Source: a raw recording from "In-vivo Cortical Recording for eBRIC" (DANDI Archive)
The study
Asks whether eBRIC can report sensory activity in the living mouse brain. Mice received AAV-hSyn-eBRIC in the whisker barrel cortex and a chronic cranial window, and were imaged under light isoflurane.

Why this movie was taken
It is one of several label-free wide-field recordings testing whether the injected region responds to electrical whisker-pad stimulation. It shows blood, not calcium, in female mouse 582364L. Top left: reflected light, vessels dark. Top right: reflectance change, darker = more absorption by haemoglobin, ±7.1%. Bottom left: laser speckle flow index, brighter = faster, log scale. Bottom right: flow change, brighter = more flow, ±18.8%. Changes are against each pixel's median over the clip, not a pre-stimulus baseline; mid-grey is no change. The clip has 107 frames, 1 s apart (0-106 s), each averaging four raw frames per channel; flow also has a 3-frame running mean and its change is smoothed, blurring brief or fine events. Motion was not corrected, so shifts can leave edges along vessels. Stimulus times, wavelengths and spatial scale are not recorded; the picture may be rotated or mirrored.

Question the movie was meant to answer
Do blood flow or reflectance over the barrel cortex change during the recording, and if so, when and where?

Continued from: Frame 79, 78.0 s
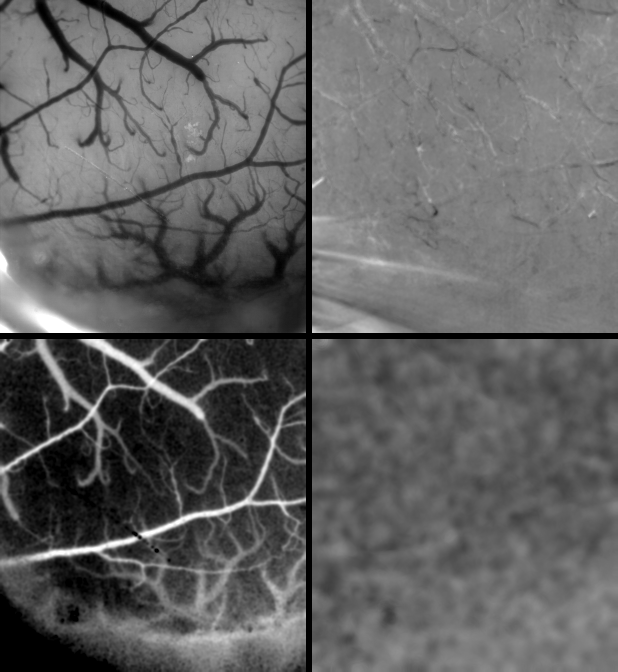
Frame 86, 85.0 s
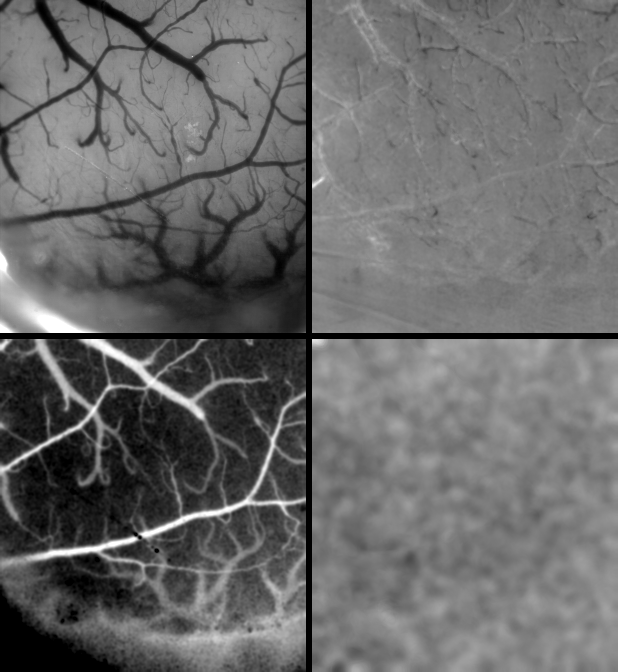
The cortex climbs out of its low, with the right side refilling before the left, as around 28 s. Flow stays low through 80 s, then the upper-right tissue reaches its median by 81 s while the left margin is lowest at 82 s (about -7%). The left catches up quickly from 83 to 84 s, and by 85 s the upper cortex is slightly above median with little difference between sides. Tissue pales by about 1% at 79 s, a second after flow fell, so the mismatch at 78 s was brief. The left stays paler to 83 s and darkens by 85 s, so haemoglobin again follows flow, probably as arterioles relax. No rise appears near 79 s; this one comes 13 s after the 72 s peak and barely passes the median, which suits an irregular, waning vasomotor swing, though a weak stimulus remains possible.

The left-hand vein is pale at 79-80 s and its trunk still is at 85 s. Paleness through a low this long weakens delayed oxygen-rich drainage as its only cause; less venous blood may contribute. The cortex hardly moves, so displacement does not explain it. The small dark patch at 79-80 s coincides with the reflective flecks, so it is not a convincing focal response.

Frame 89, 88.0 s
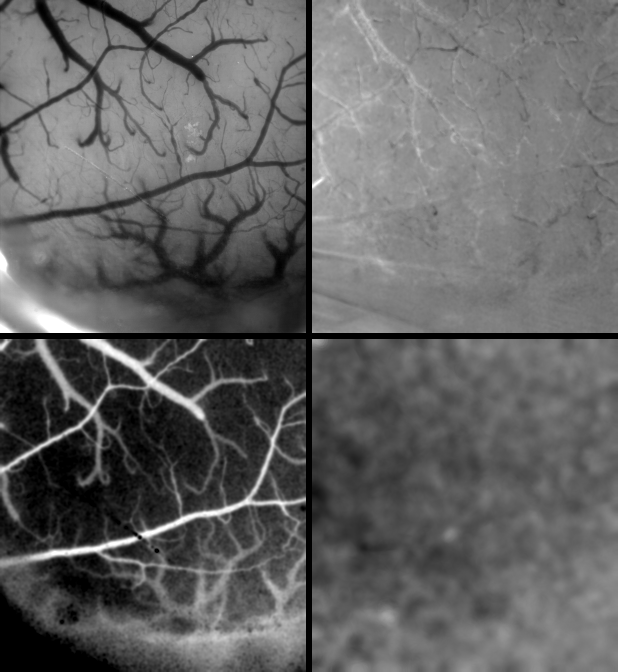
The left cortex cuts its rise short and slides back into a low, so the recovery at 85 s was a weak crest that barely passed the median. Flow falls first on the mid-left side by 86 s, is below its median across most of the upper cortex by 87 s, and is lowest there at 88 s (about -9%), while the lower-right tissue changes least. Arterioles supplying the left have probably regained tone.

Upper-left tissue absorbs most at 86 s, just after the flow crest, then swings about 2% paler between 87 and 88 s, consistent with small vessels emptying shortly after flow drops. A low about 3 s after the crest repeats the 72-75 s sequence in the mid-left tissue and suits slow vasomotion; no stimulus-like surge appears.

The left-hand vein's trunk stays paler than its surroundings, by about the same amount as at 85 s, so the vein's pallor at 88 s mostly follows the paling of the whole left side. It is not tied to a preceding strong surge, which again weakens delayed oxygen-rich drainage; less venous blood, or better-oxygenated blood, remains possible.

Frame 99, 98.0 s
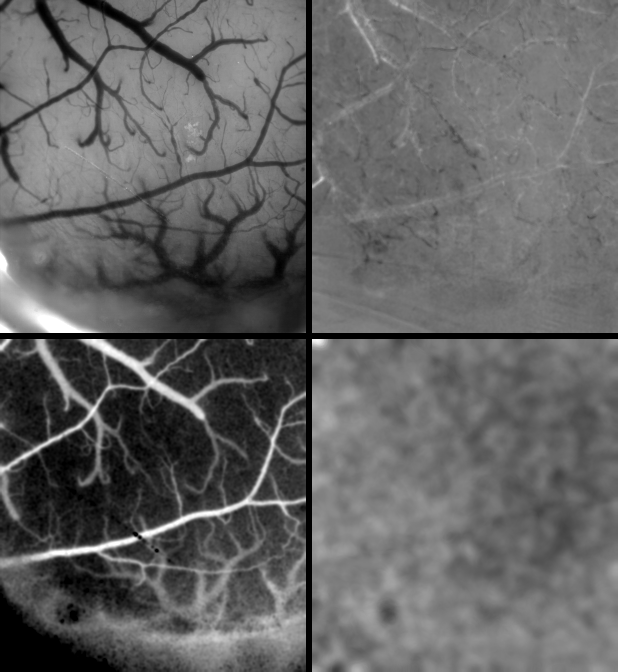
The cortex passes its low from left to right before the left starts a modest rise. The left recovers only part way by 90-91 s, to about -4%, while the upper-right tissue falls to about -10% at 92 s, its deepest low so far and deeper than the left's at 88 s. The right then refills slowly. Flow is a few per cent below its median throughout at 95 s, sags again at 96 s, then climbs to about its median on the left by 98 s while the right stays 4-5% low.

Tissue on the right is palest at 93 s, and left tissue absorbs more in brief steps at 91, 94 and 98 s, so haemoglobin still broadly follows flow, probably as arterioles tighten on the right and relax on the left. Neighbouring territories are therefore swinging separately, which fits local vasomotor control better than one shared stimulus response. Blood pressure or state changes could lower both.

The main artery, its right-hand branch and the left part of the slender probable artery turn pale along their lengths by 95-98 s. The cortex has shifted by only a few hundredths of a pixel, so displacement is unlikely; better-oxygenated blood or slight narrowing could explain it.

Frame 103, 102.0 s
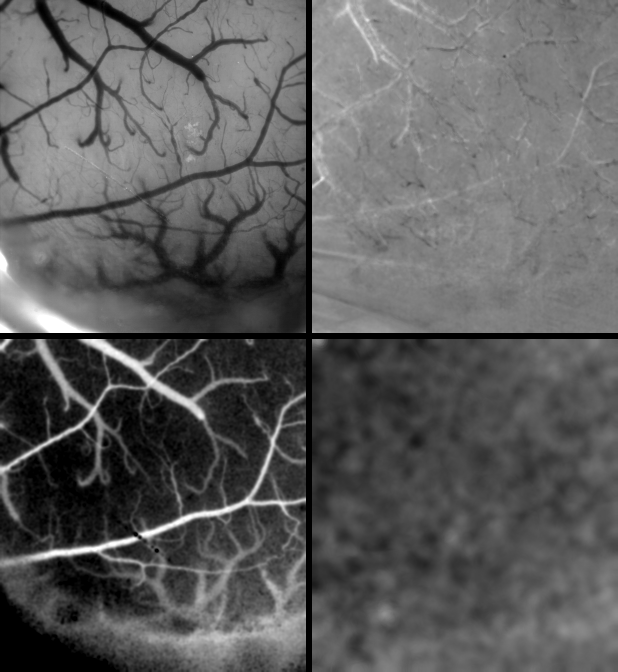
The left cortex crests weakly at about 99 s, then falls into its deepest low so far. Flow in the upper-left tissue is only about 2% above its median at 99 s, evens out with the right at 100 s, drops broadly at 101 s and is about 11% below median by 102 s. The upper-right tissue (about -5%) and lower margin lose least, so the left leads both the rise and the fall here.

Left tissue absorbs most at 99 s and central tissue at 100 s, and the left has cleared to slightly pale by 102 s, so haemoglobin follows flow, probably as arterioles relax and then regain tone. The steep fall from a small crest suits a return of arteriolar tone, or a fall in arousal or blood pressure, more than the aftermath of a strong stimulus response.

The main artery's pale band weakens as flow falls, which argues against the narrowing I suggested at 98 s. The left-hand vein stays paler than the nearby tissue, with the cortex almost still, so its blood is probably scarcer or better oxygenated. The small dark spot at 100 s lies by the reflective flecks and is not a convincing focal response.

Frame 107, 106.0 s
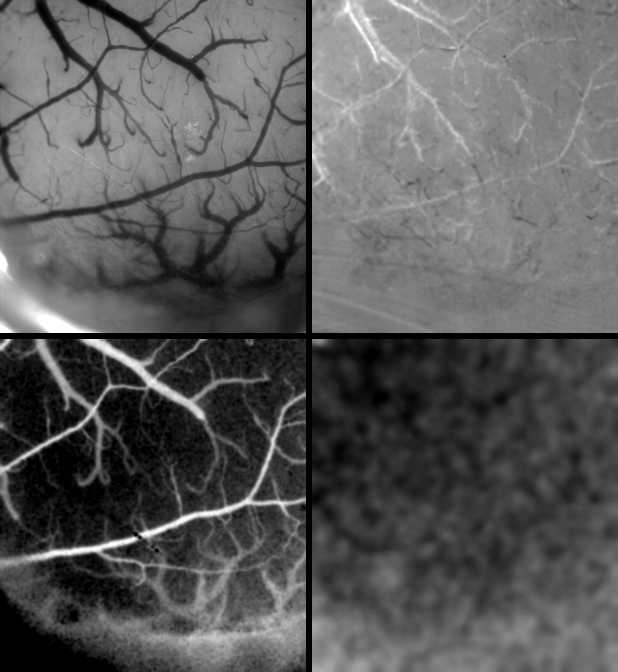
The cortex ends the clip in its deepest broad low. The fall that began at 101 s continues through 103-104 s and bottoms out without recovery by 106 s. Flow is lowest around the left-hand upper vein, about -14%, and less reduced at the upper right, about -10%, while the lower margin changes least. Upper tissue becomes paler by 105 s, so arterioles there have probably regained tone and small vessels hold less blood. A long low also followed the 72 s crest, so this suits slow vasomotion, but a fall in arousal or blood pressure could add to it.

Both upper veins' branches pale distinctly by 105-106 s with the cortex in place, so less venous blood or better oxygenation is likely.

Across the recording, flow and absorption clearly change, most strongly in the left and central upper cortex. The swings ride on a slow decline: upper-cortex flow averages about 6% above its median in the first quarter and 5% below in the last. Without stimulus times, the swings cannot be assigned to the whiskers.

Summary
The barrel cortex is supplied by pial arteries and drained by veins. Arterioles too small to resolve here set local flow, probably by relaxing and regaining tone.

Flow surged broadly, peaking at about 2-3 s (about 16% in central tissue, locally saturating the display), then fell by 6 s. Further surges came at about 10 s and 16-17 s, the third favouring the left. After a lull and a dip at 26-27 s, left-weighted rises followed near 31, 45, 51-52, 57-61, 72, 85 and 99 s. The 51-52 s surge was the steepest and most one-sided, and had faded by 54 s. The right had its own low at 91-93 s (about -10%), and the clip ended in its deepest broad low (103-106 s, about -14% at the upper left). These swings ride on a slow decline in flow from start to end.

Tissue absorption usually deepened with flow and eased as it fell, so small vessels probably gained and lost blood, although oxygenation could contribute. Rises came 5-15 s apart, with early crests loosely near multiples of 7 s; neither this nor a 14 s rhythm stands clearly above chance. Irregular vasomotion, or bursts of cortical activity, which trigger blood-flow responses in rats under deeper isoflurane (PMC8504408), would suit this. Arousal, blood pressure or stimuli could also contribute.

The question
Partly answered. Flow and reflectance over the injected region clearly change. The strongest flow gains are at 1-4 s (broad, strongest in central and mid-left cortex) and 51-52 s (left margin and upper-left tissue), with smaller rises at 10, 16-17, 45, 57-61 and 72 s and weak crests at 31, 85 and 99 s. The clearest lows are at 26-27 and 38-42 s (left), 78-82 s, 88 s (left), 91-93 s (right) and 103-106 s. Deeper tissue absorption accompanies most rises, and the cortex moves little during them, which supports a real blood response. Two other recordings of this mouse show similar irregular swings and also start high, so neither feature is special to this clip. Changes are relative to the clip median, and no stimulus times are known. The movie therefore cannot show that whisker stimulation caused any surge, nor place a whisker barrel.

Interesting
1. Left and right cortex swing with different strength and sometimes out of step: the right refilled first near 28 and 81 s, and reached its low about 4 s after the left at 88-92 s. There is no fixed lead overall. Neighbouring arterial territories may regulate tone separately. Moderately sure; test with longer unstimulated recordings, regional cross-correlation and arteriole diameter imaging.

2. The left-hand upper vein and the vein at the left margin go from darker than the nearby tissue (about 5% and 3% at 0 s) to paler (about 2% at 106 s), while the arteries change much less. This survives correction for the small early tissue displacement, which by contrast explains most of the apparent early flow gain along the veins. Venous blood may become scarcer or better oxygenated, perhaps as anaesthesia or metabolism changes. Moderately sure of the change, unsure of the cause; test with two-wavelength oximetry and blood-gas monitoring.

3. Haemoglobin can trail flow briefly: tissue absorption held as flow fell at 76-78 s, then paled at 79 s, and peaked at 86 s just after a flow crest. Small vessels may empty a little after flow drops. Low confidence, because the flow signal is averaged over three seconds; test with faster sampling and separate oxy- and deoxyhaemoglobin measurements.

